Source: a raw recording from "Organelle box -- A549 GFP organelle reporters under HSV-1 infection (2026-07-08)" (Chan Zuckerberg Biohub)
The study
Live A549 human lung adenocarcinoma cells, each well carrying one GFP-tagged organelle marker, are left uninfected or given mCherry-tagged herpes simplex virus 1 at MOI 3 and imaged on a spinning-disk confocal.

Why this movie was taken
It is one of 32 infected fields (wells B2, C2) with this marker, collected alongside 18 uninfected fields (A2, D2); nobody chose it for what it shows. Four panels of one field: top left, GFP-TOMM20 (mitochondrial outer membrane), a maximum projection that may not span the whole cell depth; top right, label-free phase, one plane; bottom left, the virus's mCherry, which fills infected cells, one plane; bottom right, Hoechst (DNA), one plane. Seven frames, at 0, 3, 6, 9, 12, 15 and 18 h after virus was added; 0.351 µm per pixel. Cells can move, divide or detach unseen between frames. Fluorescence is shown at fixed contrast with gamma 0.7, and the brightest parts can saturate; bleaching, drift and focus are not corrected. Fields of one well may overlap and are not independent replicates.

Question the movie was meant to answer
Do the mitochondrial marker, cell shape, nuclei and viral mCherry signal change over 18 h after virus is added, and if so when and in which cells?

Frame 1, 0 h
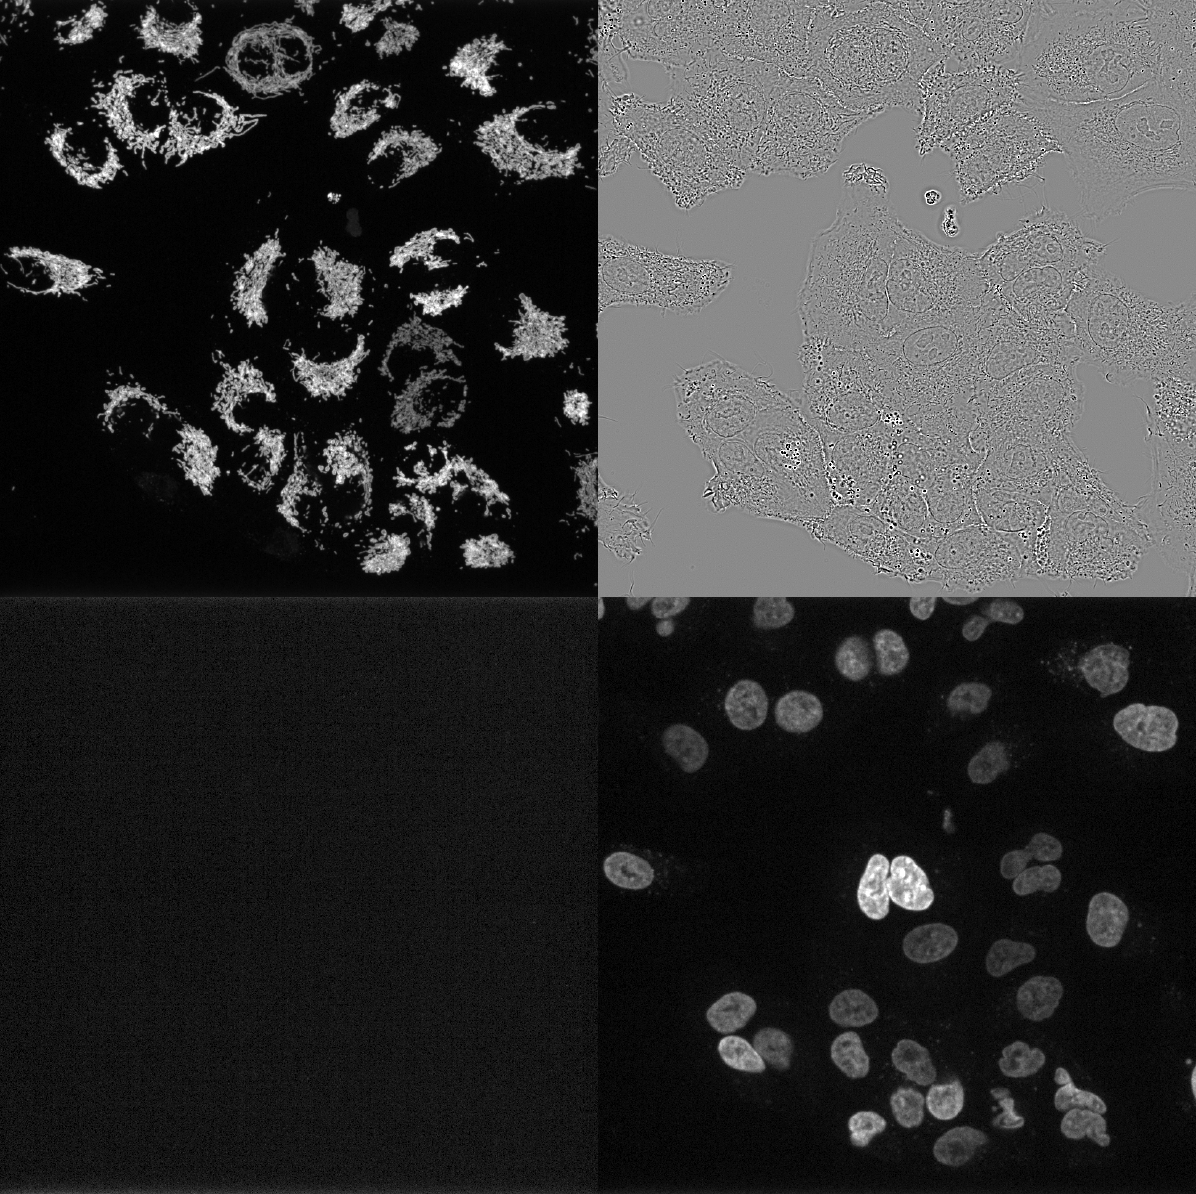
These A549 cells, a lung epithelial cancer line, are attached, spread and apparently healthy, and none yet shows viral expression: the mCherry panel is at background, as expected before incoming genomes could be transcribed and translated. In other work, HSV-1 capsids ride microtubules to the nucleus and inject their DNA through nuclear pores, and viral genes then switch on in waves while replication compartments displace host chromatin. At MOI 3 most cells should receive virus, though unevenly.

GFP-TOMM20, a receptor of the outer-membrane protein import complex, outlines mitochondria, whose shape and position reflect the balance of fission and fusion and motor transport along microtubules. Here they form dense crescents of short rods and tubules beside or around each nucleus, with a few scattered outward. A few cells are dimmer, one of them probably binucleate, with long filaments encircling two adjacent nuclei, and a couple are almost unlabelled; this probably reflects unequal transgene expression, so each cell is best compared with itself.

Phase shows flat cells in cohesive islands with granular cytoplasm and thin edges. Most nuclei are oval with textured chromatin, but several are already lobed or fragmented and one adjacent pair is unusually Hoechst-bright, so those features cannot later be credited to infection. The experiment asks how this organisation changes as the virus takes over.

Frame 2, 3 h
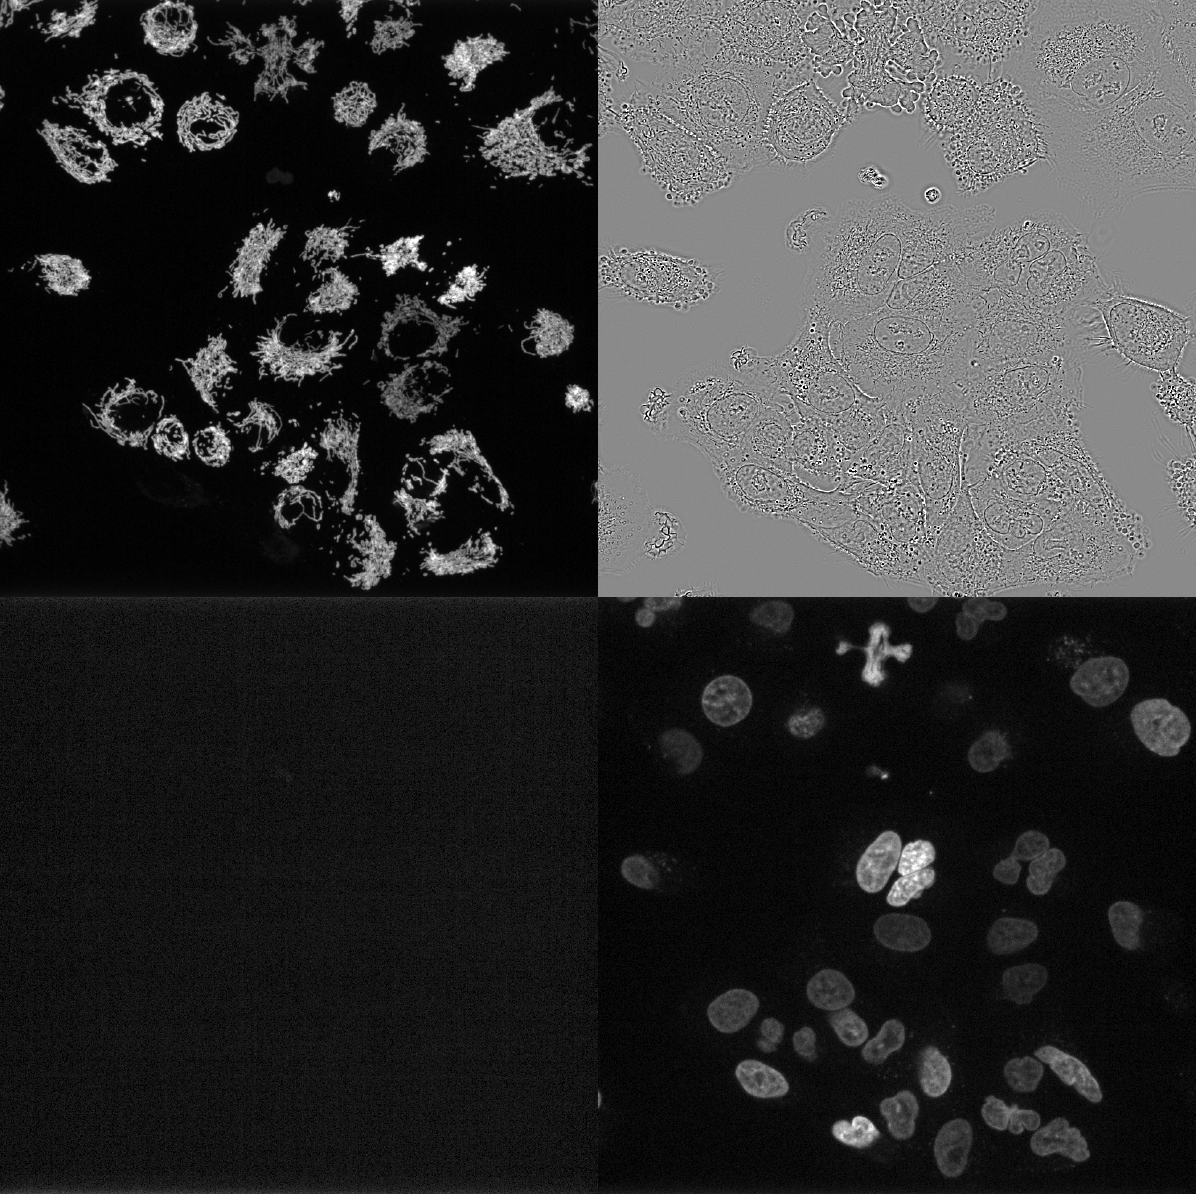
The cells are still growing and dividing, with no viral expression detectable in them; the only faint mCherry trace lies over floating debris, so infection may still be silent or below detection.

The dim binucleate cell has entered an abnormal mitosis. Its condensed chromatin forms a four-armed cross, the cortex blebs and mitochondria spread outward. This suggests multipolar mitosis, perhaps because a binucleate cell carried extra centrosomes; such divisions occur in cancer lines without virus. Other cells divide normally: one of the Hoechst-bright pair has apparently become two smaller nuclei with two mitochondrial masses, and in the lower island two small nuclei now sit in compact mitochondrial rings where one cell lay before.

Mitochondria in many cells have lengthened from short rods into tubules, suggesting that fusion is outpacing fission. Three uninfected fields show no comparable lengthening over the same three hours, which favours an effect of the inoculum or early infection over simple recovery from handling. One island-edge cell has contracted, leaving retraction fibres, which alone is not evidence of viral damage.

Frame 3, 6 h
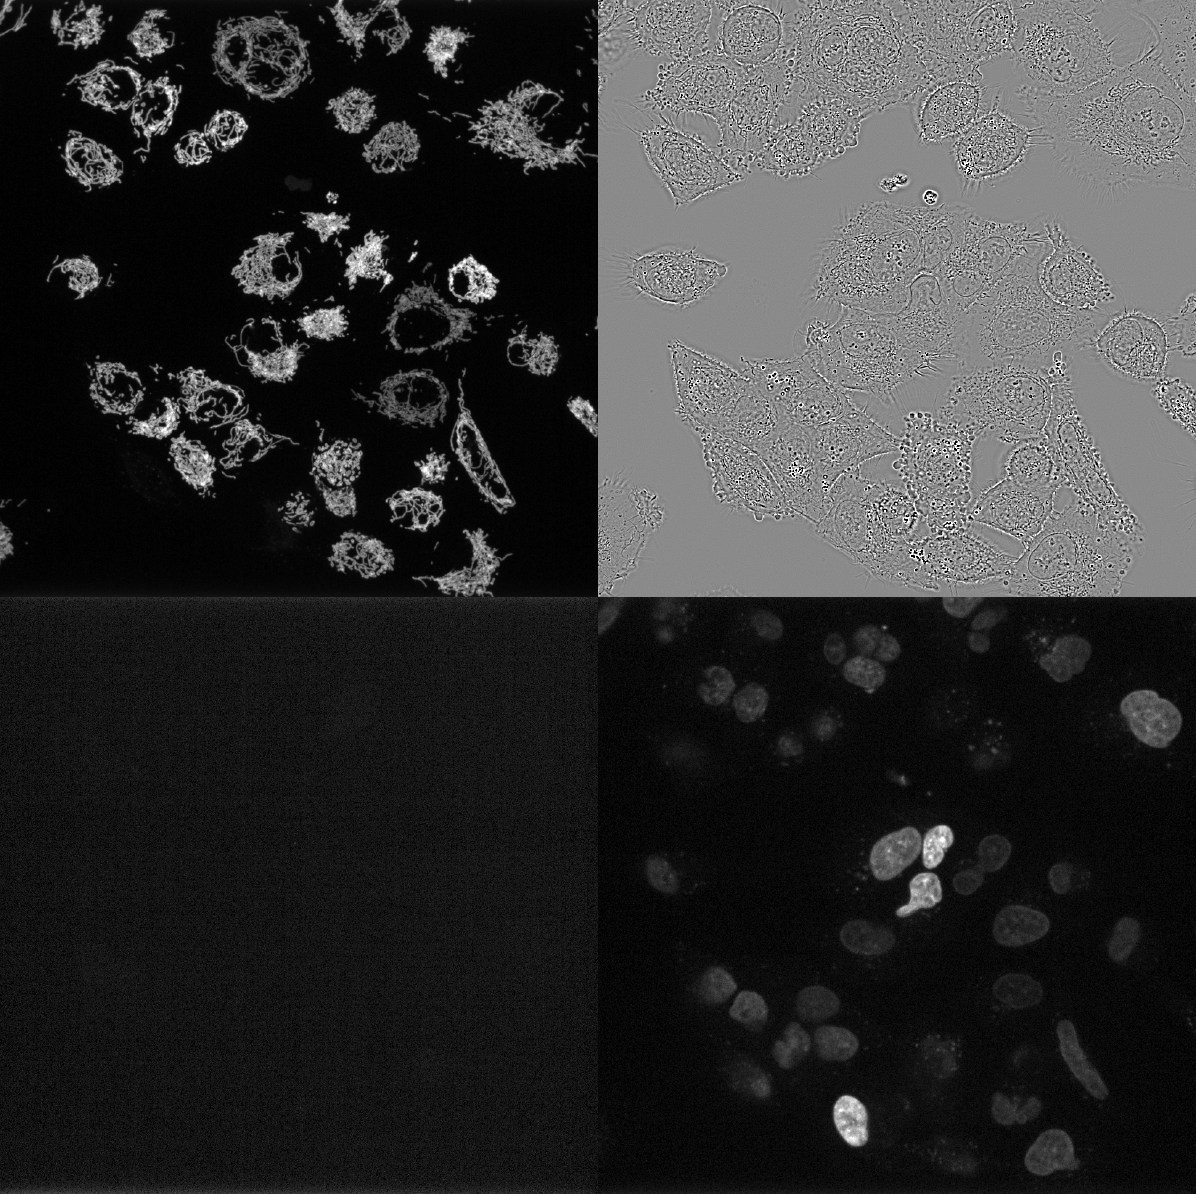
Viral gene expression is just becoming detectable: at least three cells, a compact one in the upper group, one at the edge of the lower-left island and one shrinking cell in the lower island, carry mCherry barely above background, while the rest are still dark.

The multipolar mitosis has ended without clean separation. Where the chromatin cross stood, one dim TOMM20 network encircles several unequal nuclei in a single large, flattened cell, so chromosome groups re-formed nuclei separately and cytokinesis probably failed. Beside it, a cell that had rounded by 3 h has divided into two small daughters, each with its own ring of mitochondria.

Many other cells are pulling inward. Their margins are thicker and fringed with retraction fibres, gaps have opened in the lower island, and one cell has become a narrow spindle with a stretched nucleus. Their mitochondria often form long tubules looped around the nucleus. One blebbing cell in the lower island instead holds short, rounded mitochondria, suggesting local fission or stress.

Uninfected fields at this time spread rather than shrink and keep short mitochondria, so contraction and elongation go with exposure to virus, though they reach well beyond the cells with visible reporter. Faint, speckled Hoechst in some cells may be nuclei outside the single plane, not chromatin loss.

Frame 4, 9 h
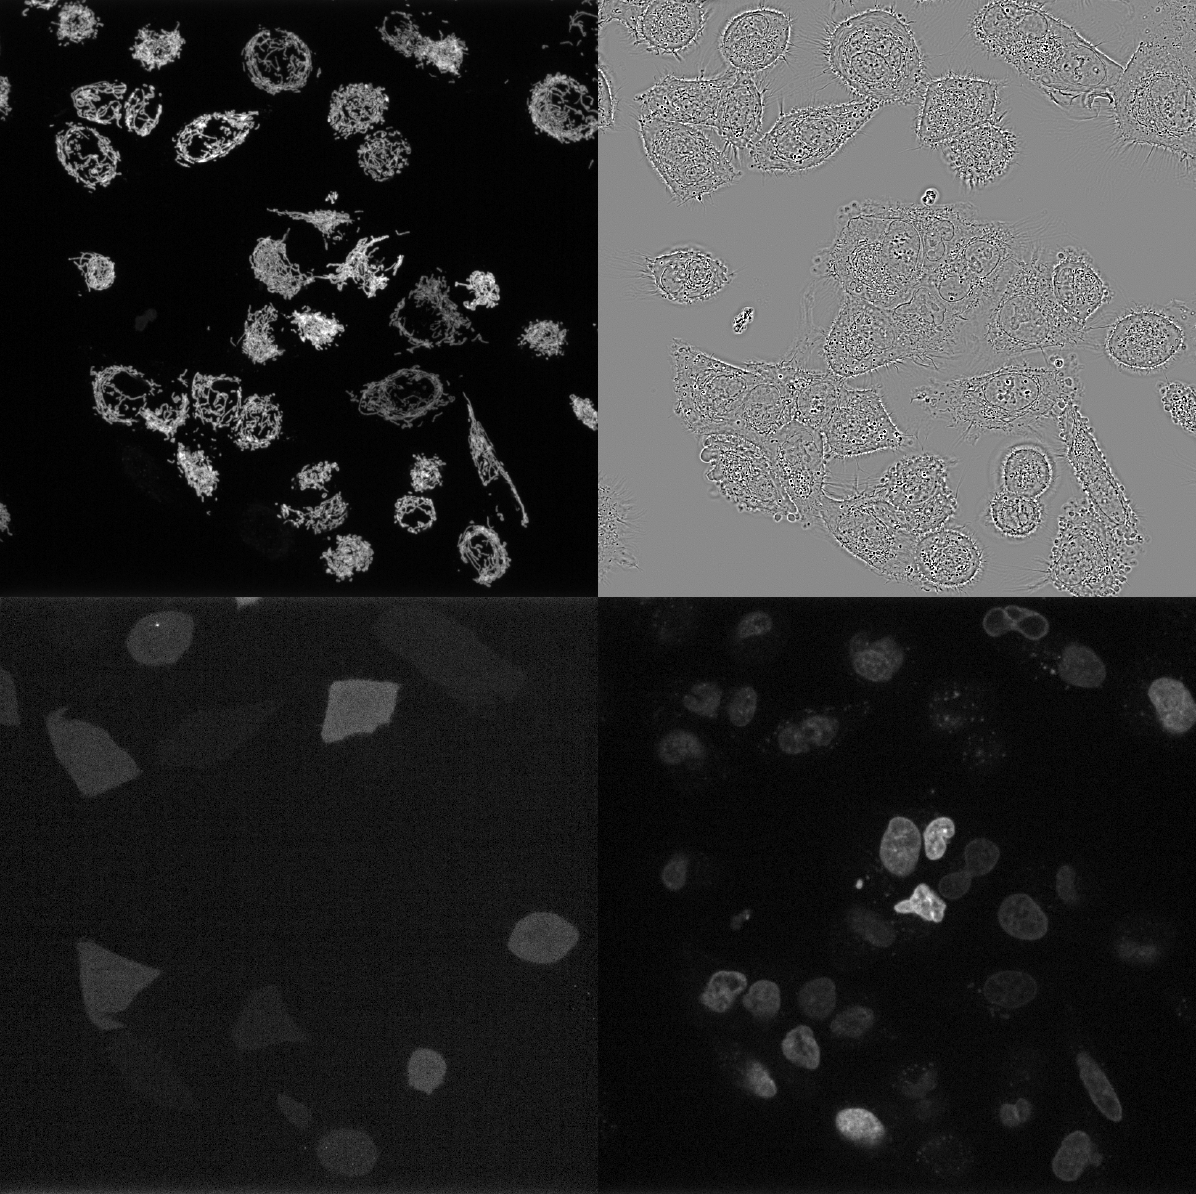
Viral gene expression has become strong: since 6 h, mCherry has risen from a bare trace in a few cells to clear signal in about a dozen, filling each to its border. The spread from barely visible to bright probably reflects differences in genome dose and in when each genome became active. Unlit cells, including the central island, may be uninfected or simply behind.

Two upper cells that were separate at 6 h now appear fused: one continuous, evenly faint mCherry-filled body holds both nuclei, with the dim mitochondria of one meeting the bright ones of the other. HSV glycoproteins can drive such cell-cell fusion in other cells (PMC12724350). The two young daughters nearby also now share one body with touching nuclei, by fusion or failed cytokinesis.

Contraction is widespread but not confined to clearly expressing cells. Several positive cells are round or sharply angular, yet the multinucleate cell and an isolated cell have also pulled in over retraction fibres without detectable mCherry.

Mitochondria have no single infected form. Some positive cells keep long perinuclear tubules, others hold compact masses of short ones, and one compact, barely lit cell touches a similar bright neighbour.

In two positive cells, one faint, Hoechst outlines nuclear rims, perhaps because replication compartments are pushing chromatin outward; with one plane this is tentative.

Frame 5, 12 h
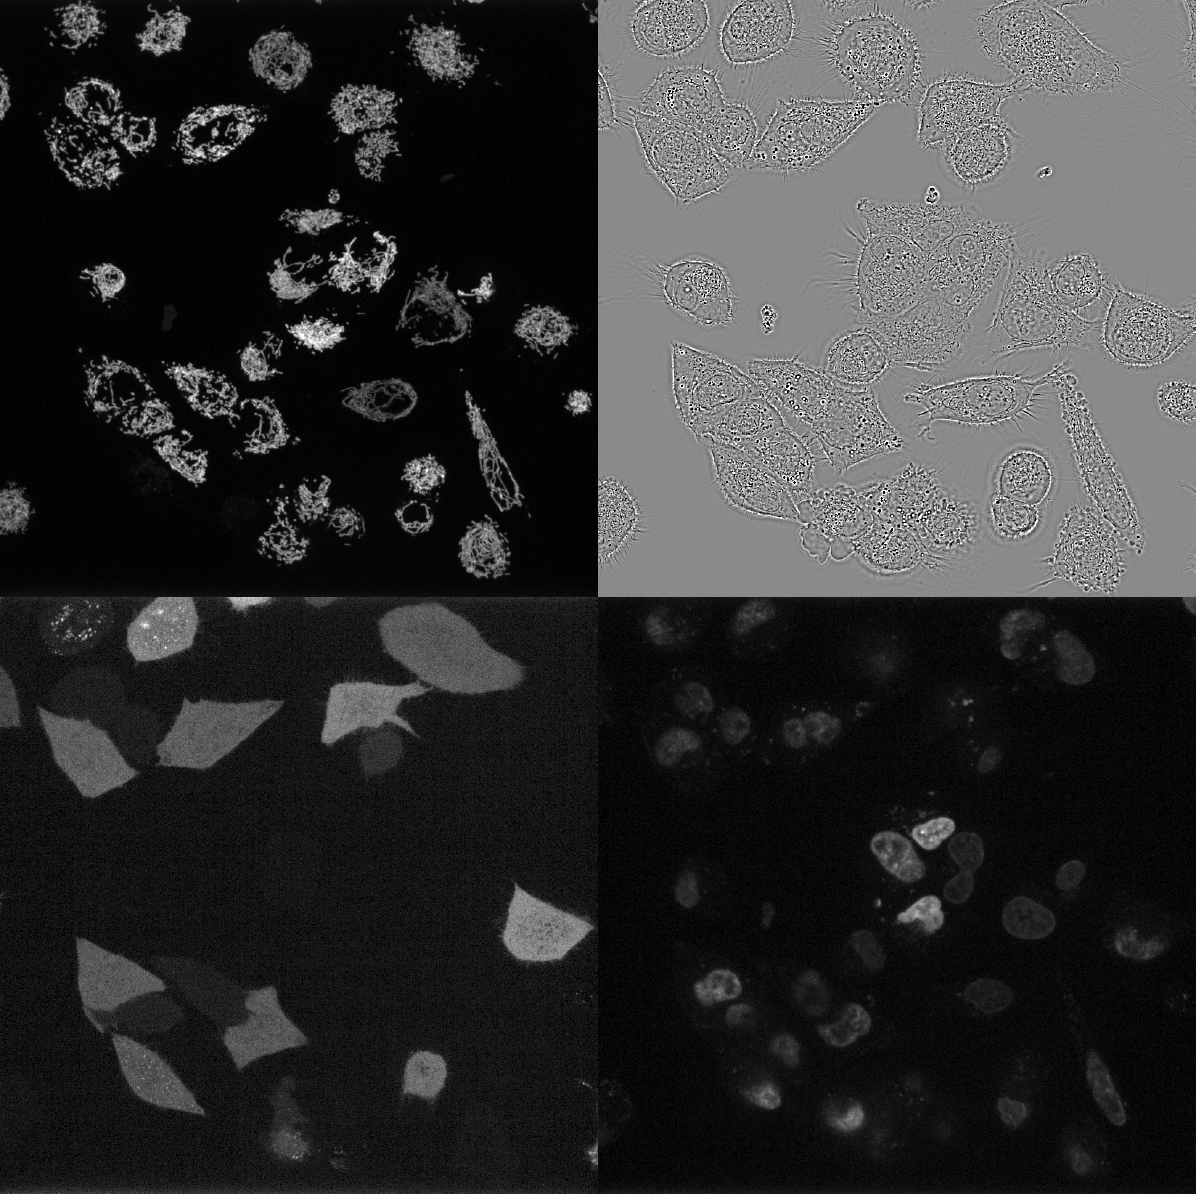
Viral gene expression is rising steeply and recruiting more cells. Cells barely lit at 9 h, including the fused upper pair and the binucleate elongated cell, now fill with mCherry, and faint signal has appeared in neighbours in the upper and lower islands. Those may be slower first-round infections, since onset can differ by more than 3 h between cells in ordinary HSV-1 infections (PMC5671993); this timing cannot show spread. The central island and the spindle cell remain essentially dark.

In the fused pair the dim and bright mitochondria have blended into one evenly labelled mass, which supports true fusion with mixing of contents rather than overlap.

Mitochondria in several expressing cells have broken from long perinuclear loops into short, scattered pieces, clearest in the lower-left island and the elongated upper cell. The unlit spindle and its dim-TOMM20 neighbour keep long tubules, suggesting that fission is gaining over fusion as infection advances. The link is imperfect: some unlit central cells also hold short mitochondria.

Expression does not simply cause rounding: the rounded right-hand cell has become angular, while the unlit dim-TOMM20 cell beside the spindle has narrowed. Some positive nuclei show patchy or peripheral Hoechst, compatible with replication compartments but unproven. Bright mCherry puncta stand out in two adjacent upper cells, one over a dim body and one over strong diffuse signal, perhaps reporter in lysosomes.

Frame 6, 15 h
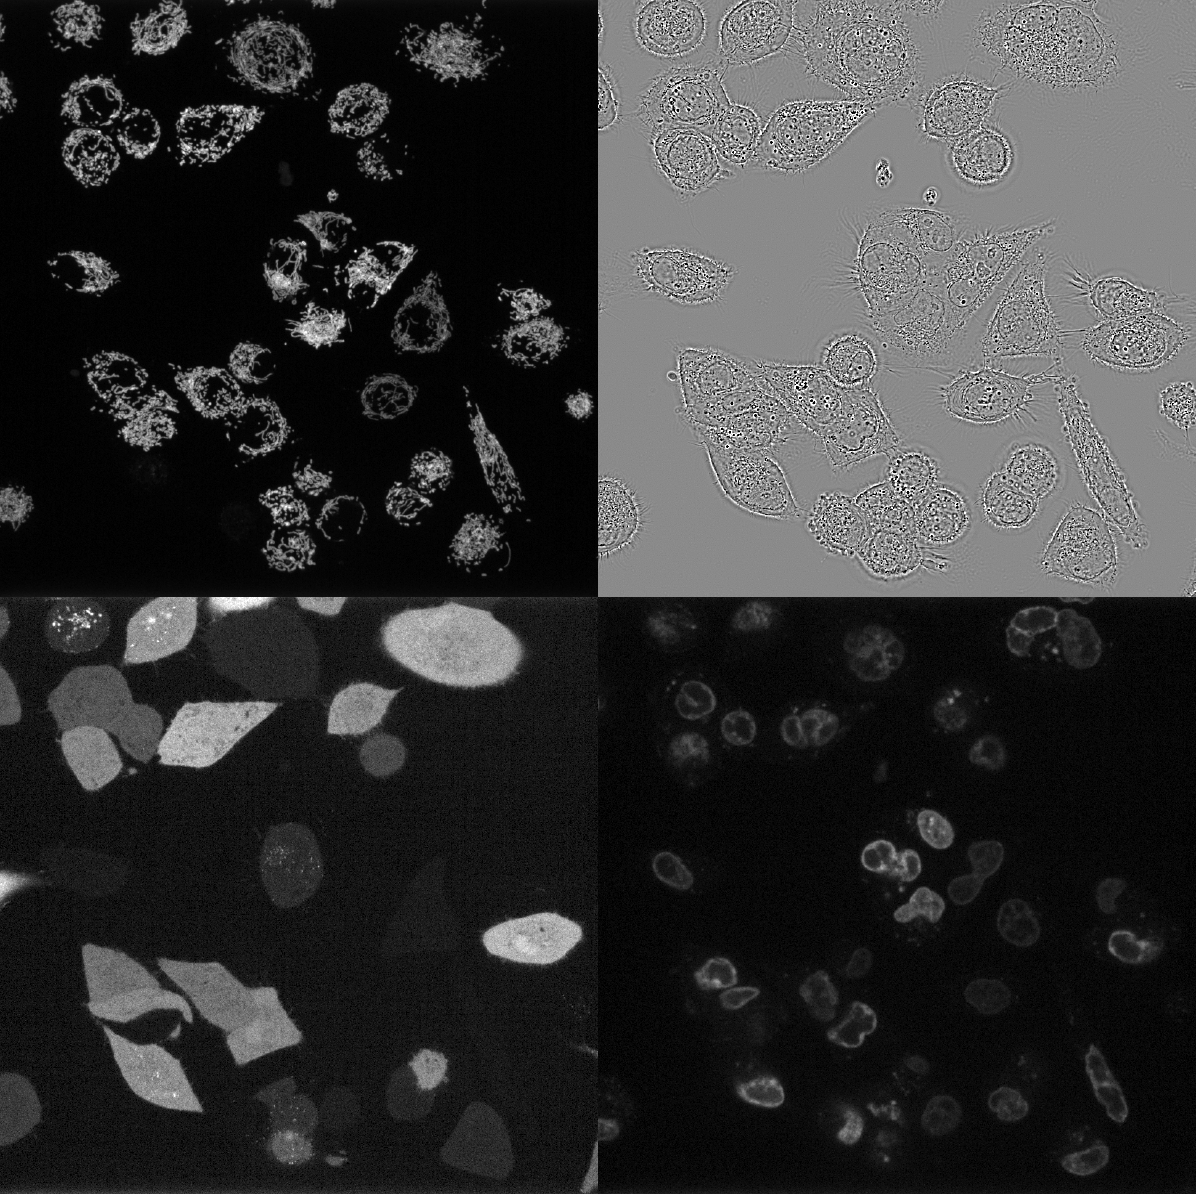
Viral expression is detectable in more cells, and viral nuclear remodelling is now more convincing. mCherry climbs in most earlier expressers and fills late starters in the upper-left group. It is newly faint in the large multinucleate cell, the isolated left-hand cell and one of the two dim-TOMM20 cells, and clear in one central-island cell. These could be slow first-round infections or early spread from neighbours.

Hoechst now lines the nuclear edge around darker interiors in many expressing cells, consistent with replication compartments pushing chromatin outward, as seen in other HSV-1 infections (PMC6832731); uninfected fields show textured nuclei instead. Better focus may sharpen these rims, but the newly positive central nucleus has changed from a textured oval into rimmed lobes. In the right-hand expresser, mCherry is enriched over the nucleus.

The spindle cell now carries a trace of mCherry barely above background, yet its nucleus is already rimmed and its long mitochondrial tubules are breaking up, so infection probably advanced further than its reporter suggests. The second dim-TOMM20 cell, still dark, keeps long tubules and a plain nucleus. Lower-island cells have rounded despite weak mCherry, showing that reporter brightness poorly predicts shape. Mitochondria are mostly short, although some central and upper cells keep tubules.

